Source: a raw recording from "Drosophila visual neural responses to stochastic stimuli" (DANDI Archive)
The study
The authors alter ion channel expression in single cell types of the fly motion-detection circuit and ask how input timing affects the speed tuning of direction-selective T4 (light edges) and T5 (dark edges) neurons.

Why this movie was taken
It is one of many recordings, not chosen for what it shows. By its label (T4T5_GC6f_Slo) it is a genetic control: a female carrying the slo overexpression transgene with no target cell type. The optic lobe of the living fly is imaged by two-photon microscopy (930 nm); T4 and T5 express GCaMP6f, brighter as calcium rises. Left: fluorescence, fixed contrast. Right: dF/F against each pixel's 25th percentile in the clip, black -30.7% to white +254.8%, dim pixels damped. The clip covers 0 to 59.69 s, 195 frames, each averaging 4 raw frames (780 of 12762), so brief events are blurred. Times assume 13 Hz; the series header says 3 Hz, taken to be an error. Visual stimuli were used, but what was shown during the clip is not stored. Stripes or uniform flicker are probably stray stimulus light. Frames appear already motion-corrected, so black margins and jumps can occur; bleaching is uncorrected. Scale is not recorded; orientation may be rotated or mirrored. Individual structures are not labelled.

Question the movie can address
Does calcium signal in T4 and T5 neurons of this control fly change during the session and, if so, where and when?

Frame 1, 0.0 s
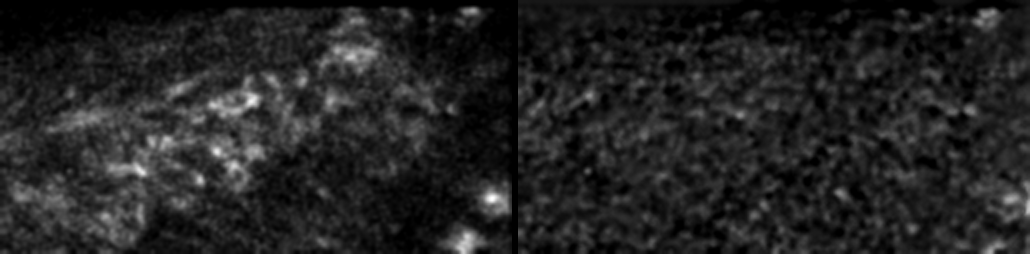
T4 and T5 neurons are the fly's first strongly direction-selective motion detectors, and in this frame most of the imaged arbor is close to its resting calcium level. From other work, T4 dendrites in the medulla compare differently timed inputs signalling light edges, and T5 dendrites in the lobula do the same for dark edges. Both send axons to the lobula plate, where four layers each receive one preferred direction. Depolarization opens voltage-gated calcium channels, so GCaMP6f reports activity, smoothed by indicator kinetics and frame averaging.

The study asks whether input timing sets speed tuning. Slo is a calcium-activated potassium channel that can speed repolarization, but this control has no target cell type for the transgene, so the circuit should behave roughly normally.

GCaMP6f fills an oblique band of bright puncta and fine processes, probably T4/T5 neurites and terminals in lobula plate neuropil, though the layers cannot be assigned. The band's resting brightness reflects indicator amount and neurite density as well as calcium, and its dF/F is low and grainy, with no coherent active patch. Only the isolated bright structures at the tissue's edge, perhaps somata or other terminals, sit modestly above baseline; activity or slight movement could explain that.

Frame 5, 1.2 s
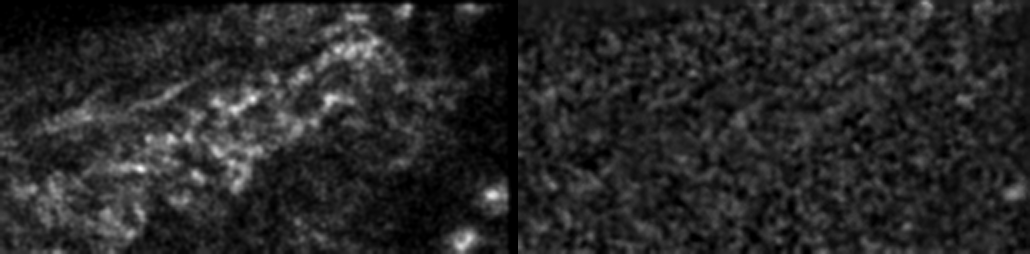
The T4/T5 arbor stays near resting calcium through this interval: no coherent patch of dF/F builds anywhere in the band, and its grain changes from frame to frame as expected from noise. T4 and T5 respond mainly to motion in their preferred direction, so quiet terminals would fit a scene with no effective motion, but a weak response, or one too brief to survive frame averaging, would look the same.

The band's puncta keep roughly their arrangement while the thin process alongside it and the band's far end look sharper, without a matching dF/F rise. This probably reflects a small shift of the brain relative to the imaging plane rather than calcium entry. The upper isolated structure at the tissue's edge stays weakly above its baseline, but its dF/F spot shrinks and changes shape, and the signal beside the image border disappears by 0.6 s. That favours movement over activity as the main cause, though a small calcium decline there remains possible.

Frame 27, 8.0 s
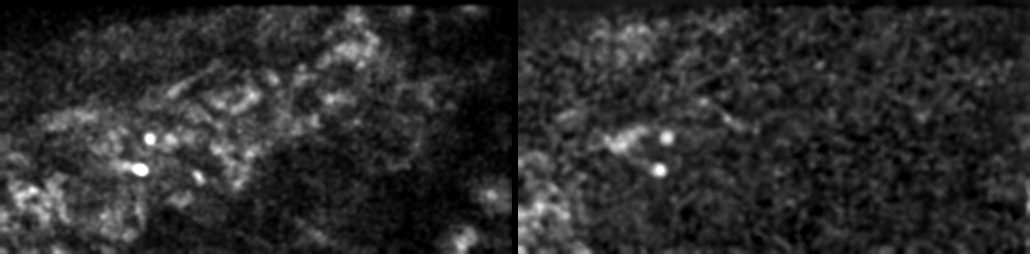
A spatially restricted subset of T4/T5 neurites has become active at the end of the band flanked by the long thin process, ending several seconds of quiet. The arbor there is still near baseline at 7.7 s, but by 8.0 s two compact puncta have risen by about 140% in dF/F, along with a short patch and fine process beside them, the loose mesh of neurites at that end of the band, and a weaker diffuse area beyond the process. The opposite half, including the lobed cluster at the band's other end, stays near rest.

The puncta brighten at their own resting positions, rises greatly outweigh losses across this half, and the tissue is displaced very little, so calcium entry is much more likely than a shift of the brain. The puncta are probably boutons or neurite cross-sections of strongly depolarized cells. T4/T5 projections are retinotopic, so local activation could mean effective motion in part of the visual field, or in directions preferred by only some cells; with no stimulus record, spontaneous activity also remains possible.

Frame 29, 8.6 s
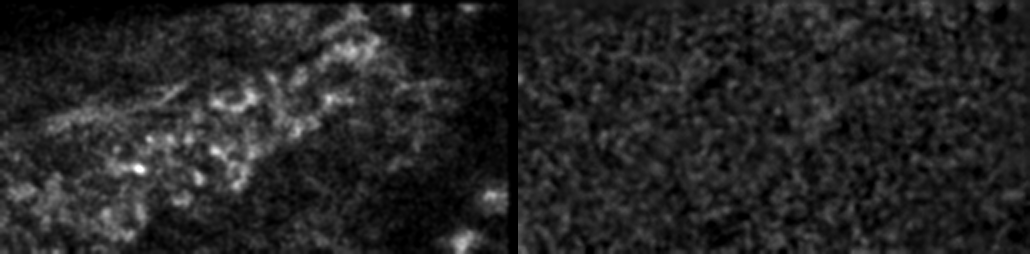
The neurites at the process-flanked end of the T4/T5 arbor clear their calcium almost as soon as they were loaded. The puncta, neighbouring patch and mesh of neurites have all fallen to about half of their peak rise by 8.3 s, and by 8.6 s only about a tenth remains, close to the noise level. The neurites therefore stopped admitting calcium within a few hundred milliseconds, and pumps and buffers cleared it within about half a second, plausible for small processes and for GCaMP6f, whose signal decays at about 1 to 5 per second at 20 °C in other work (PMC5138832).

Several separate structures decline in nearly the same proportion while keeping their resting positions, which fits a shared brief drive followed by clearance better than movement. The thin process beside the band shows no loss of sharpness at 8.0 s, so it gives no evidence that the brain left the plane. The diffuse area beyond the process disappears within one frame, faster than the rest, so its origin is less certain. A single brief volley in a few neighbouring cells would explain the main event.

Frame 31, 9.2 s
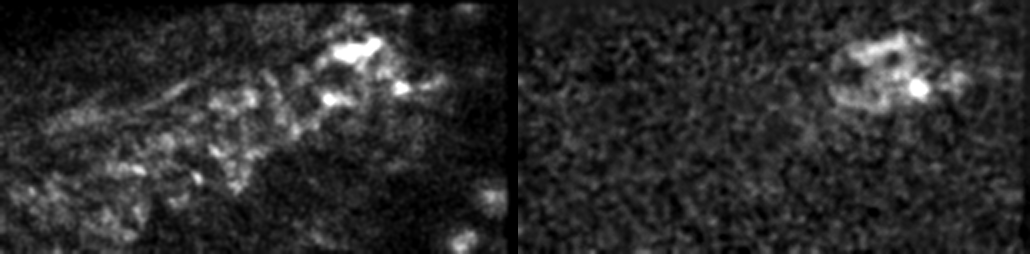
A local group of T4/T5 neurites at the end of the band with the lobed cluster takes up calcium quickly, at the opposite end from the cells that fired at 8.0 s. At 8.9 s only one short stretch along the cluster, on the band's upper edge, has begun to rise. By 9.2 s that stretch is strongly active, along with the opposite edge, the neurites between them, a very bright punctum and a fainter process beyond it. The rest of the band stays near baseline, and the thin process and isolated structures hold their places, so movement explains this poorly.

Depolarization has probably opened voltage-gated calcium channels in neighbouring cells. The punctum, dim at rest, shows the largest dF/F partly because its baseline is low. Given retinotopy, two groups at opposite ends firing about a second apart probably serve different parts of the visual field. Effective motion entering each part in turn would fit, though the stretch between them stayed silent, so separate stimuli or spontaneous firing are equally possible. The staggered onset could reflect a moving edge or different thresholds. Activity on both edges might involve more than one lobula plate layer, but the layers cannot be identified here.

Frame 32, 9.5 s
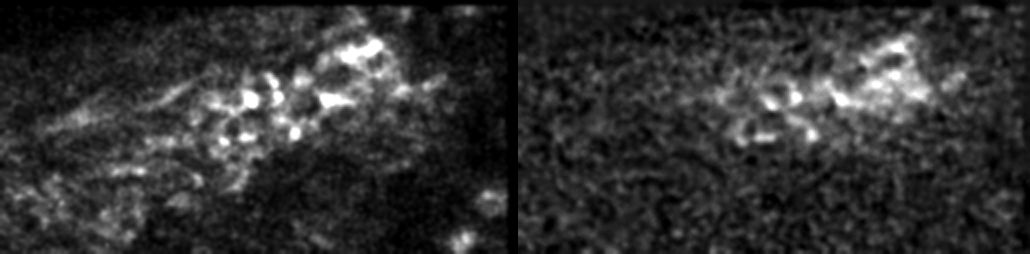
Activity is recruiting T4/T5 neurites progressively along the band: within one 0.3 s frame, calcium rises in a new group near the band's middle, which was at baseline at 9.2 s. Several compact puncta and short segments brighten there on both sides of the band, in raw GCaMP6f as well as dF/F. The end that responded first is already past its peak in places. Its brightest punctum and upper edge have dimmed, though the neurites between the edges remain elevated, and the far half is still quiet.

The thin process and isolated structures stay in place, so this is calcium entry rather than movement. Because T4/T5 terminals are retinotopic, the ordered advance fits an edge crossing the visual field and exciting neighbouring columns in turn. That makes a moving stimulus likelier than unordered spontaneous firing, though without a stimulus record it remains inference. The separate hot puncta are probably boutons of strongly driven cells. The lingering signal behind them partly reflects slow indicator decay.

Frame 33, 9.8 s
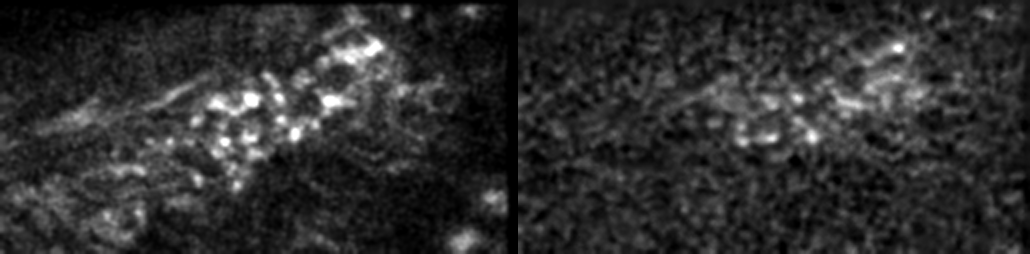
The T4/T5 response is now mostly subsiding, and the end of the band that was recruited first is clearing calcium fastest. The broad elevation between its two edges has thinned within 0.3 s to weak segments, leaving one compact hot spot at the tip of the upper edge. The middle group, recruited later, holds up better: its lower puncta stay well above baseline while the upper ones dim. Decline in roughly the order of recruitment suggests excitation has moved off the first cells, with pumps, buffers and indicator decay setting how quickly the signal fades. The longer-lasting puncta may be boutons that took up more calcium or were driven later.

The advance has not clearly continued. Only a faint rise appears just beyond the middle group and along the thin process, which also looks sharper, so a small focus shift could explain it. The far half remains quiet. An edge that stopped, or left the visual field these neurites serve, would fit, but this weakens the case for a sustained sweep.

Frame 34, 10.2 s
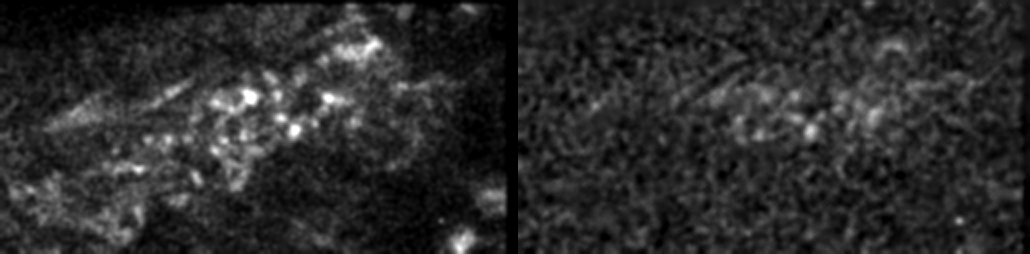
The T4/T5 response keeps decaying, and no new stretch of the band is recruited. The hot spot at the tip of the upper edge, the strongest signal at 9.8 s, falls within 0.3 s to a faint arc, and the short segment between the two groups loses most of its dF/F while staying bright in raw GCaMP6f. That segment's remaining brightness therefore mostly reflects its high resting signal. The middle group's lower puncta have dimmed too; one remains the clearest signal, perhaps a bouton that took up more calcium or is still weakly driven.

A small diffuse patch among the first-recruited neurites now stands out, but paired dark and light streaks along the thin process and the changed shape of an isolated edge structure indicate slight tissue movement, so renewed calcium entry there is uncertain. The far half stays quiet. The local drive has probably ended, leaving calcium clearance and indicator decay, which further weakens the case for a sweep along the whole band.

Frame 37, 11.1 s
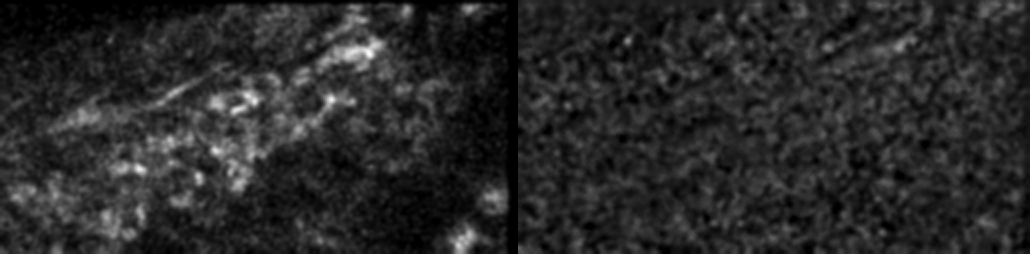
The T4/T5 response has mostly ended: calcium in the mid-band neurites returns to near resting level by 11.1 s, with no new stretch recruited. Most of the remaining dF/F is lost by 10.5 s, including the diffuse patch among the first-recruited neurites, so that patch was not the start of a second response. The middle group's strongest lower punctum outlasts its neighbours, keeps about a third of its peak rise at 10.8 s, then falls close to the noise.

The rise took about 0.3 s per group, but this punctum lost its calcium signal with a time constant near 0.8 s. GCaMP6f alone can decay at 1 to 5 per second at 20 °C in other work (PMC5138832), so indicator kinetics could account for this, with weak continuing drive or slow calcium clearance as alternatives.

The lobed cluster has not fully recovered. After its fast fall it holds at about 20% dF/F above the clip's typical level from 10.5 to 11.1 s, clearly higher than before the bout, and appears as a faint streak on the upper edge. Low continuing drive or residual calcium would fit, although a dark partner beside the streak means slight tissue movement could contribute. The process-flanked half was not recruited in this bout.

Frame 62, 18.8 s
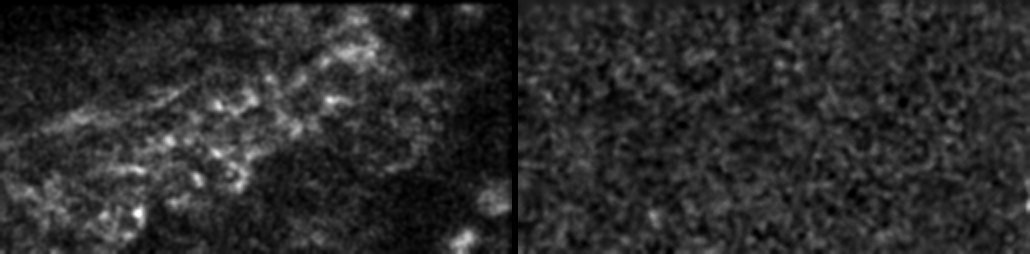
The T4/T5 arbor keeps firing weakly for about three seconds after the main response, then rests. By 12.3 s a short run of lower-edge mid-band neurites has taken up calcium, about 80% above baseline; it halves by 12.6 s and is gone by 12.9 s, so a brief drive to one or a few cells is likely. Just as it fades, the lobed cluster, still slightly elevated since the earlier response, rises again at 12.9 to 13.2 s, with a brief rise in the punctum beyond it, and once more at 14.2 s along a row of small sites, reaching nearly half of its earlier peak. From 14.5 s it falls back to rest. The cells that led the response near 9 s were therefore re-excited rather than simply clearing calcium, although no ordered advance along the band follows.

Later a single compact punctum, in the process-flanked half that responded at 8.0 s, brightens from about 15.4 s, peaks at roughly 50 to 60% from 16.6 to 17.5 s, nearly disappears at 18.2 s and is elevated again at 18.8 s. Its neighbours do not change with it, and sideways tissue shifts do not track it. Repeated calcium entry into one bouton would fit, but a focus change affecting this small structure cannot be excluded. The arbor otherwise rests, so the earlier responses left no lasting calcium elevation.

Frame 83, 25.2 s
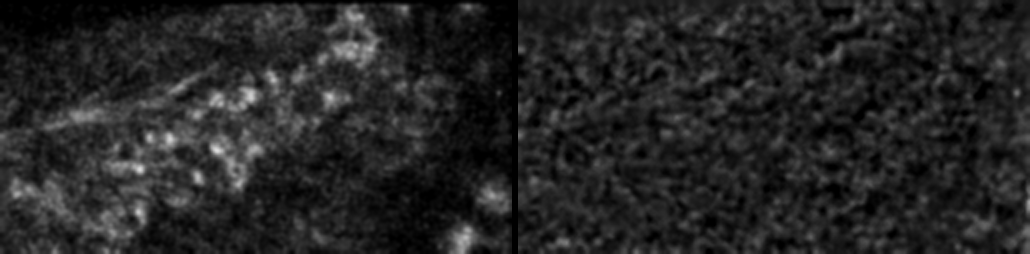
The T4/T5 neurites stay near resting calcium for this whole interval, with no group recruited and dF/F at noise level throughout most of the band. Neither an effective moving stimulus nor strong spontaneous firing seems to have reached these cells, though weak or very brief responses could be lost in averaging.

The exception is the single punctum that was elevated at 18.8 s. It returns to baseline by 20.3 s, rises again to about 30 to 40% dF/F from 21.2 to 22.2 s, then fades to rest by about 24 s. Because this waxing and waning is confined to one small structure, it could be a bouton taking up calcium in repeated weak bouts. It could equally be a punctum lying at the edge of the focal plane, since a small focus change would affect it most, and the movie cannot separate the two.

By 25.2 s the thin process is longer and crisper and paired dark and light streaks follow the band's upper edge. The brain has probably shifted slightly, so these differences say little about activity. The return to a stable baseline fits neurons that respond in discrete bouts rather than with steadily climbing calcium.

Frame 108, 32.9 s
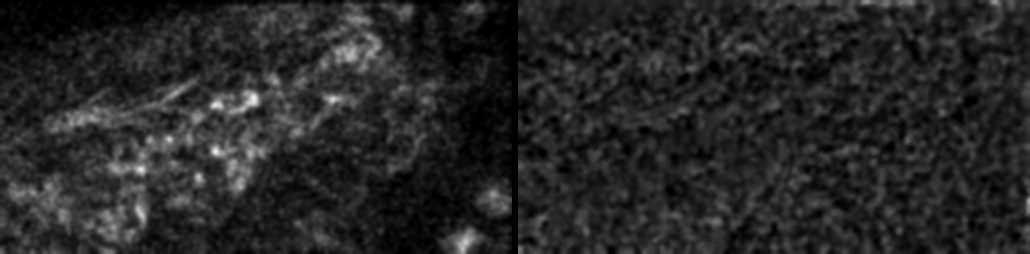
The T4/T5 neurites remain near resting calcium, with no group recruited and dF/F at noise level across the band in every frame examined. A response like the one near 9 s, which took over a second to clear fully, would probably have left a trace, but a weak or briefer one could be missed. The quiet suggests that no effective motion reached these cells, or that any stimulus lay outside their receptive fields or preferred directions.

By 32.9 s the thin process beside the band looks forked, and fine neurites beyond the band's opposite edge are sharper. Only faint paired light and dark streaks accompany the process in dF/F, so slight movement of the brain, bringing different neurites into focus, explains this better than calcium entry. The low, steady baseline shows no sign of calcium building up between bouts, although uncorrected bleaching could hide a slow rise.

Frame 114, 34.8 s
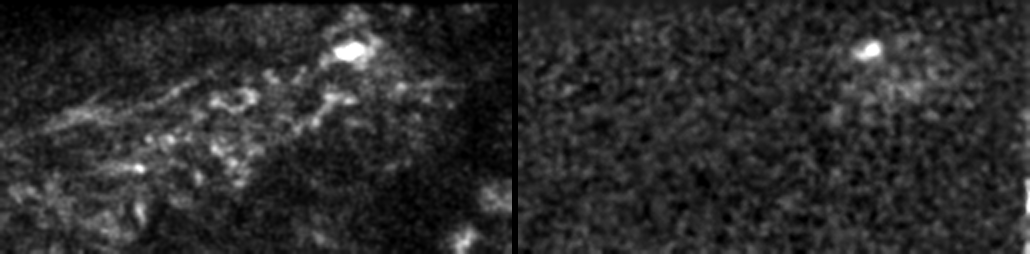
T4/T5 neurites are active again after more than ten seconds of quiet, and the drive is very local. Up to 34.2 s the band stays near resting calcium, with only a faint streak along the thin process at 33.5 to 33.8 s, probably slight movement. By 34.5 s one compact site in the lobed cluster at the band's end takes up calcium sharply, and by 34.8 s it is stronger and larger, with a weak diffuse rise across the neighbouring neurites. The rest of the band stays at baseline.

The site brightens strongly in raw GCaMP6f while other structures roughly hold their places, so calcium entry explains it better than a focus shift. It is probably one or a few tightly packed boutons of strongly depolarized cells. The weaker surround, also growing, could be neighbouring columns driven near threshold, or out-of-focus neurites. This appears to be the end recruited first near 9 s, so a moving edge entering the same part of the visual field is possible, but no advance along the band is visible yet.

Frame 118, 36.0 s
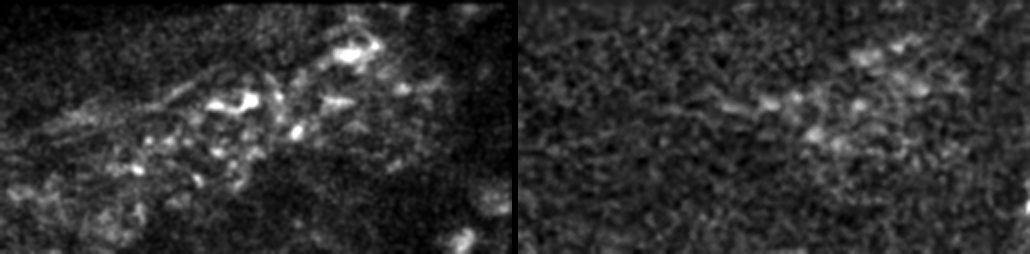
The T4/T5 response spreads from the band's end to its middle, although the first cells remain active. The lobed cluster and the punctum beyond it both peak at 35.1 s, dip together at 35.4 s and recover together at 35.7 s, when the punctum reaches its highest level. By 36.0 s the cluster has fallen to about half of its 35.1 s rise. Meanwhile a segment of the mid-band upper edge brightens at 35.7 s, followed by 36.0 s by scattered puncta between the edges and along the lower edge. The joint dip suggests drive that paused briefly and returned to neighbouring cells, rather than one input to each site, though a short focus change could also dim both at once. The faint streak running out along the thin process could be slight movement.

The order, from the lobed end to the middle, resembles the bout near 9 s, but the middle now follows by about 1.2 s rather than a few tenths of a second. An edge crossing the same retinotopic columns at another speed or contrast becomes more plausible. It remains inference, as the intervening neurites were not recruited in a clean sequence. The process-flanked half stays quiet.

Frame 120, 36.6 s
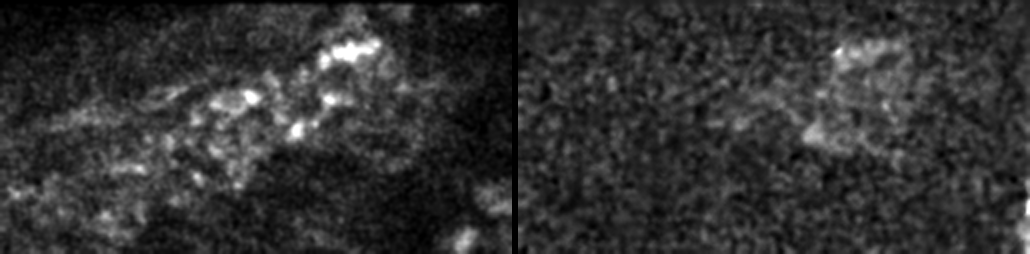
The T4/T5 response continues on both edges of the band, peaking on the lower edge slightly before the upper. The lower-edge punctum and its neighbour, already loaded at 36.0 s, take up calcium sharply by 36.3 s, to about 170% dF/F, and lose about a third of that rise by 36.6 s. A drive lasting a few hundred milliseconds, followed by clearance and indicator decay, would explain this. The upper-edge cluster starts to rise again at 36.3 s, while the lower edge is still climbing, and is strongest at 36.6 s, most clearly at its tip nearest the middle. The mid-band upper segment peaks at 36.3 s and remains moderately elevated.

This return weakens my 36.0 s reading of a shift from end to middle, and with it a single edge crossing in one direction. The two edges overlap in time rather than strictly alternating, so repeated local drive fits, as do cells with different preferred directions responding slightly out of step, though the layers remain unidentified. The broad weak rise between the edges probably comes from less driven or out-of-focus neurites. The process-flanked half stays quiet.

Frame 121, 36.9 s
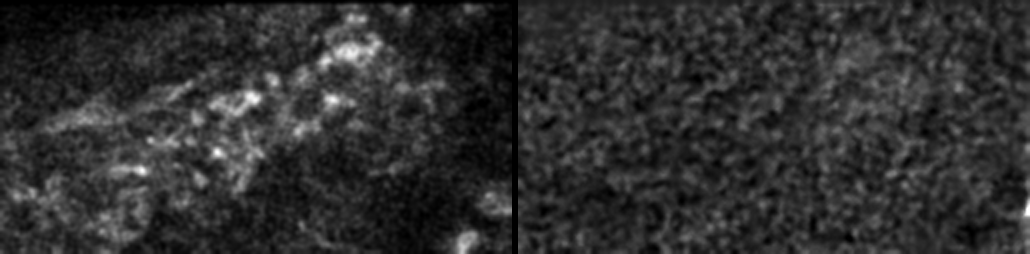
The T4/T5 response ends abruptly: within 0.3 s the cluster on the upper edge loses nearly two thirds of its dF/F and the lower-edge punctum about three quarters, leaving a faint, diffuse residue around the cluster and the neurites beyond it. The two sites dim together, so drive has probably stopped at both, with calcium pumped out and buffered. The site beyond the cluster hardly changes in the same step, keeping roughly 40% dF/F, as expected if local drive or clearance differs between neurites.

The lower punctum had recovered with a time constant near 0.8 s after the 9 s bout, yet now loses most of a higher peak within about 0.6 s. Weaker calcium loading cannot explain that, and the indicator is the same, so the slower recovery near 9 s probably included continuing weak drive. Here the drive seems to have stopped cleanly.

The tissue moves slightly sideways, but far less than the width of these structures, and a pure shift would not dim separated sites while sparing the one between the cluster and the border. Calcium clearance is therefore the better explanation, although a small focus change could sharpen the drop.

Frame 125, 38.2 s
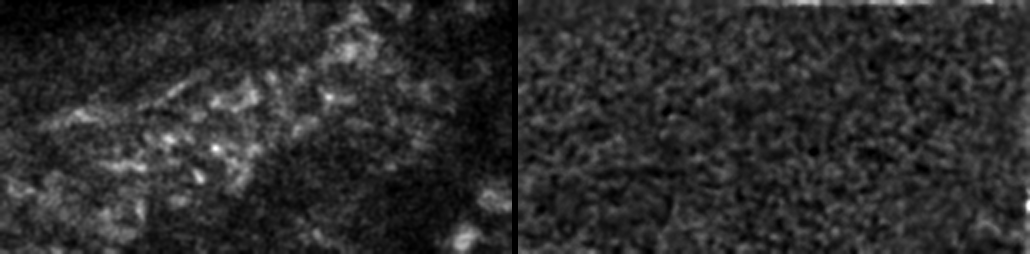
The T4/T5 neurites finish clearing the last bout and return to resting calcium. The faint residue noted at 36.9 s shrinks by 37.2 s to a weak patch among fine neurites just beyond the cluster at the band's end, still about 50% above baseline at its centre. It falls to about 20% by 37.5 s and into the noise by 37.8 s, while the cluster itself declines smoothly over the same frames. Nothing new is recruited through 38.2 s.

After the fast drop at 36.9 s, recovery therefore has a slower tail of nearly a second. Residual calcium in the neurites, continuing weak input to the cells beyond the cluster, or slow release of calcium from GCaMP6f would all fit. The thin process changes length and a strip appears at the image border, so small brain movements continue, but they do not leave a dF/F signal at the cluster. With no lasting elevation there, the bout looks transient and local, like the one near 9 s.

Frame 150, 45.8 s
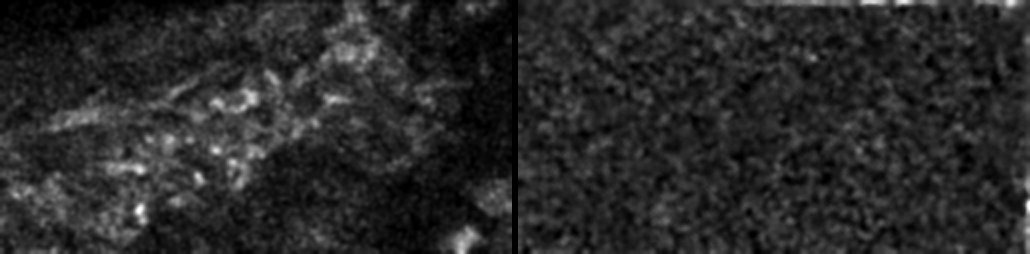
T4/T5 neurites at the process-flanked end of the band take up calcium strongly, about three seconds after the bout at the opposite end. From 38.5 to 39.4 s this end, where the arbor leaves the imaged field, is already elevated by about 30 to 50% dF/F. At 39.7 s two adjoining compact sites jump to very high dF/F, among the largest responses in the clip, and hold at 40.0 s, when another small site nearby also brightens. The signal then falls by half in about 0.5 s and is gone by about 41.2 s. The rest of the band stays at rest.

Nearby structures keep their places and the decline is smooth over several frames, so calcium entry followed by clearance explains this far better than tissue moving into view. The slow prelude and sudden jump suggest weak drive that then became strong in one or two boutons, though part of the group may lie outside the field. It could be a separate retinotopic location reached by a stimulus, or spontaneous firing.

Afterwards the neurites return to rest. One lower punctum in the same half is intermittently brighter by 20 to 45% up to 45.8 s, which could be weak calcium entry or refocusing.

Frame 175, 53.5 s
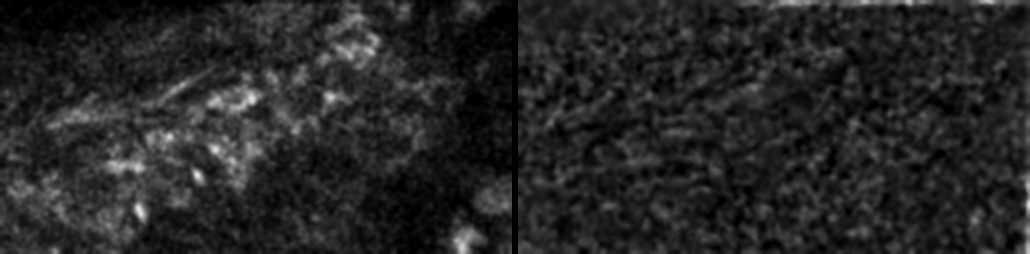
The T4/T5 neurites stay near resting calcium for almost all of this interval, with no stretch of the band recruited. The only clear departure is one compact site in the lobed cluster, which brightens at 51.7 to 52.0 s and is back at baseline by 52.3 s. Its neighbours and the cluster as a whole barely change, so a brief, weak drive to one bouton is the likeliest reading, although a focus change at so small a site cannot be ruled out. The middle of the band and the process-flanked end are silent. These neurites therefore probably received no strong effective motion in their preferred directions, although a weak response, or one much shorter than the frame time, could have been missed.

The lower punctum in the process-flanked half dims into its surroundings by 47.4 to 49.8 s and is modestly brighter again from about 51.7 s, a change of roughly 15 to 20% above its usual level. Such slow waxing and waning in a single structure could be refocusing or weak calcium entry. By 53.5 s, faint light and dark streaks run along the thin process and the band's length, pointing to slight brain movement rather than a new response.

